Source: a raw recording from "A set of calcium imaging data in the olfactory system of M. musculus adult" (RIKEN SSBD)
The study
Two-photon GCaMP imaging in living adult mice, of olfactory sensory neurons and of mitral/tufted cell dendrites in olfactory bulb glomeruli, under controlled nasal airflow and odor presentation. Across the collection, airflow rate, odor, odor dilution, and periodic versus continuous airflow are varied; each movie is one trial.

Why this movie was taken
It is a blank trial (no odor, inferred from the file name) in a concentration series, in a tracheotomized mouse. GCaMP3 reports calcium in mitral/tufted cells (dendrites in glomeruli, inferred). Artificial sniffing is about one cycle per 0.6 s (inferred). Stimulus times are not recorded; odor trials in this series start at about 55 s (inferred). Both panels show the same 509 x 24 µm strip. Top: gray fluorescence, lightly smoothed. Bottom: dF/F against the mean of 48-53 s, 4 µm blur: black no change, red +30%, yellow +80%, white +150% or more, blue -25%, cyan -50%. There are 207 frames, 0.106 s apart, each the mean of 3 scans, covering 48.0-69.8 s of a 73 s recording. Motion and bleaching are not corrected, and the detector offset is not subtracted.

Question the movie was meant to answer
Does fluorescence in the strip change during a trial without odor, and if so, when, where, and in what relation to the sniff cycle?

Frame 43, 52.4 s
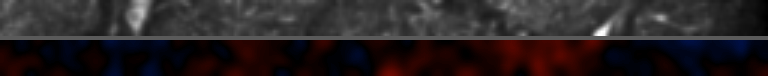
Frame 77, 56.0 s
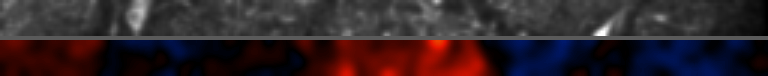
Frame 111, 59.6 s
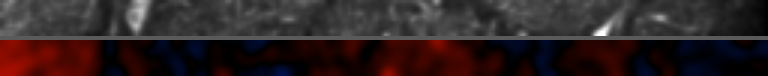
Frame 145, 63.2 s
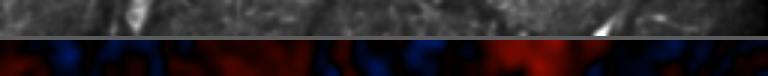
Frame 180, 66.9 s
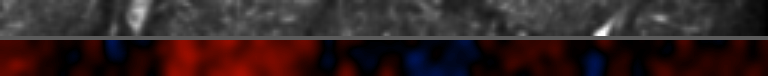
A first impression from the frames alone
Odor-like, non-adapting plateau of about 7 s in a blank trial, with its largest peak just before it ends. Seen: calcium steps up at about 55.4 s and peaks on twelve successive sniffs. The strongest peak is near 61.5 s, the next is less than half as high, and the troughs are back at or below baseline by about 62.5 s. The kymograph shows the same sharp-sided block. The left territory keeps its ordinary sniff swing throughout, so a general change in airflow should have shown there too. Inference: a timed input to one glomerulus, such as residual odor in a line or valve, a mislabelled blank, or a flow step that only some receptors sense. The lack of decline and the larger last peak suggest steady input or a local gain that offsets adaptation.

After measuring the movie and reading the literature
Odor-like response pattern during a no-odor trial
In one mouse olfactory bulb recording labelled as having no odor, one patch stayed more active for about eleven sniffs while a second patch rose briefly and two others quietened, much as if a weak odor had been switched on and off.

The tests that would settle the cause (other blanks, the weakest odor trial, a valve or flow record) could not be run, because no other movie could be opened. What follows rests on one trial.

In this blank trial the far-left patch of presumed mitral/tufted dendrites does what the first reader described. Its sniff-averaged signal rises from 1% to 19% above baseline between 55.3 and 61.9 s and returns to 0%. Eleven sniffs are fully raised, with a partial twelfth. There is no decline, and the largest peak (38.7%) is the last full one. That last swing stands about three standard deviations above the nine before it, but it is a single sniff. Onset is graded over three sniffs; offset is abrupt. Movement is unlikely: injecting a 2 µm shift changes the patch by at most 2.6%, and bright landmarks are stable. A small change of focus cannot be tested in a separate channel. Frame averaging cannot create a 6.6 s plateau.

The event is wider than one patch: 4 of 6 regions change. A middle region rises at nearly the same time and then fades by about 60 s. Two territories fall, recovering at the sniff where the plateau ends. Fitted freely, those two decreases are not significant (p 0.07 and 0.17); tested over the plateau's own window they are (p 0.019 and 0.007), while two other regions show nothing (p 0.50 and 0.42). The first reader excluded a flow change because the neighbouring territory kept its swing. It did not: its swing drops by 15%. Opposite signs and steady sniff timing still speak against a simple flow change (inference).

Sustained, adapting and suppressed responses together are what odor commonly produces (PMC8059884; PMC11908152), and onset agrees with the inferred odor time. Some glomeruli respond to picomolar odor (PMC9352350). I therefore favour residual, solvent or mislabelled odor on the valve schedule, about 55%. This is inferred.

The main rival, about 28%, is spontaneous network activity. The middle region was already up at 53.5 s, before the nominal onset, and other unscheduled events occur in the strip. The first 48 s are not in the movie, so the rate of such events is unknown. A valve-linked flow step is about 10%.

The source paper is probably Iwata et al. 2017, which was not in the open collection and was not read. Nothing opened describes such a block in a blank trial, but the searches were short. If the map matches the odor trials, this is a contaminated control and ordinary; if plateaus occur at random times, it is spontaneous and more interesting.

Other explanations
1. Spontaneous or network-generated glomerular state, with lateral suppression of neighbours. About 28%. FOR: M ramps before 55 s; other unscheduled events in the strip; inhibition from L could make B and I mirror it (r=-0.76 and -0.61; 0 of the 31 circular shifts as strong, so p cannot go below about 0.03). AGAINST: onset coincides with the nominal odor time; only one L plateau in 22 s. The first 48 s of the recording are not in the movie, so the rate of such events is unknown.

2. Valve-linked change of airflow or pressure sensed by some receptors. About 10%. FOR: B swing falls 15% and recovers at the L offset, so the first reader's argument that the neighbour is unchanged fails. AGAINST: opposite signs in different regions; R swing changes little (15.4 to 13.4, contrast p=0.12) and sniff timing does not clearly move. Receptor-specific flow effects remain possible.

3. Movement, focus, bleaching or light artefact. About 2%. FOR: slow drift of about 0.16 µm by the end, y under-measured; no calcium-independent channel. AGAINST: injected 2 µm shifts give at most 2.6% in L; stable bright structures, anatomical border, opposite signs in adjacent territories.

4. Gain that offsets adaptation, with a true end surge (first reader). About 5% as a specific mechanism. FOR: last swing about 3 SD above the others. AGAINST: one sniff, one trial; cycle mean only 2 SD above; weak steady input alone can give a non-adapting response.

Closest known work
NEAREST OPENED: PMC8059884 (passages read). Glutamate and calcium signals on mitral/tufted tufts show sustained, adapting, facilitating and suppressive responses over successive sniffs of odor. Same: these response types, sniff-linked, on the same kind of dendrites. Differs: odor was given; here the trial is labelled blank. What is left as new is only that the pattern appears in one trial labelled blank, with the cause unknown.

PMC11908152 (passages read): in mitral/tufted glomeruli, stronger excitation goes with stronger suppression of others. Same: both together. Differs: known odor, awake mice.

PMC9352350 (passages read): glomeruli respond at sub-picomolar to nanomolar odor; blank and solvent controls were included, and eductors washed against inter-trial contamination. Same: makes a trace-odor response plausible. Differs: sensory input imaged; no such blank response in the passages read.

PMC13116878 (passages read): glomerulus-specific basal activity driven by spontaneous firing, airflow and slightly by ambient odor. Same: activity without delivered odor. Differs: awake, stable map; no seconds-long block in the passages read.

PMC4585128 (abstract only): habituation after 30 s odor. Background only.

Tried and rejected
- Opening neighbouring trials of the same mouse: not available.
- Movement, duplicated frames, saturation: rejected, with an injected-shift control. Focus: unlikely, but no independent channel.
- Global brightness change: rejected, adjacent territories change in opposite directions.
- Projection, averaging or excerpting: each frame is the mean of 3 scans, about 0.1 s, and blur is a few µm; neither can make a 6.6 s plateau with a border. The 48-53 s baseline sets the zero but not the step, which is also present against 62.4-66 s. Excerpting hides the first 48 s, so rarity cannot be judged. Averaging and about 5.7 frames per sniff can distort the last peak.
- Sniff-timing shift in L: not seen (14, 20, 14 degrees).
- The first reader's premise that the left territory keeps its ordinary swing: rejected for B (22.3 to 19.0).
- "One glomerulus": rejected, since M, B and I change too.
- "Twelve" equal peaks: eleven full and one partial.
- My colour decoding of the lower panel gave smaller values than the gray panel; numbers rest on the gray panel.

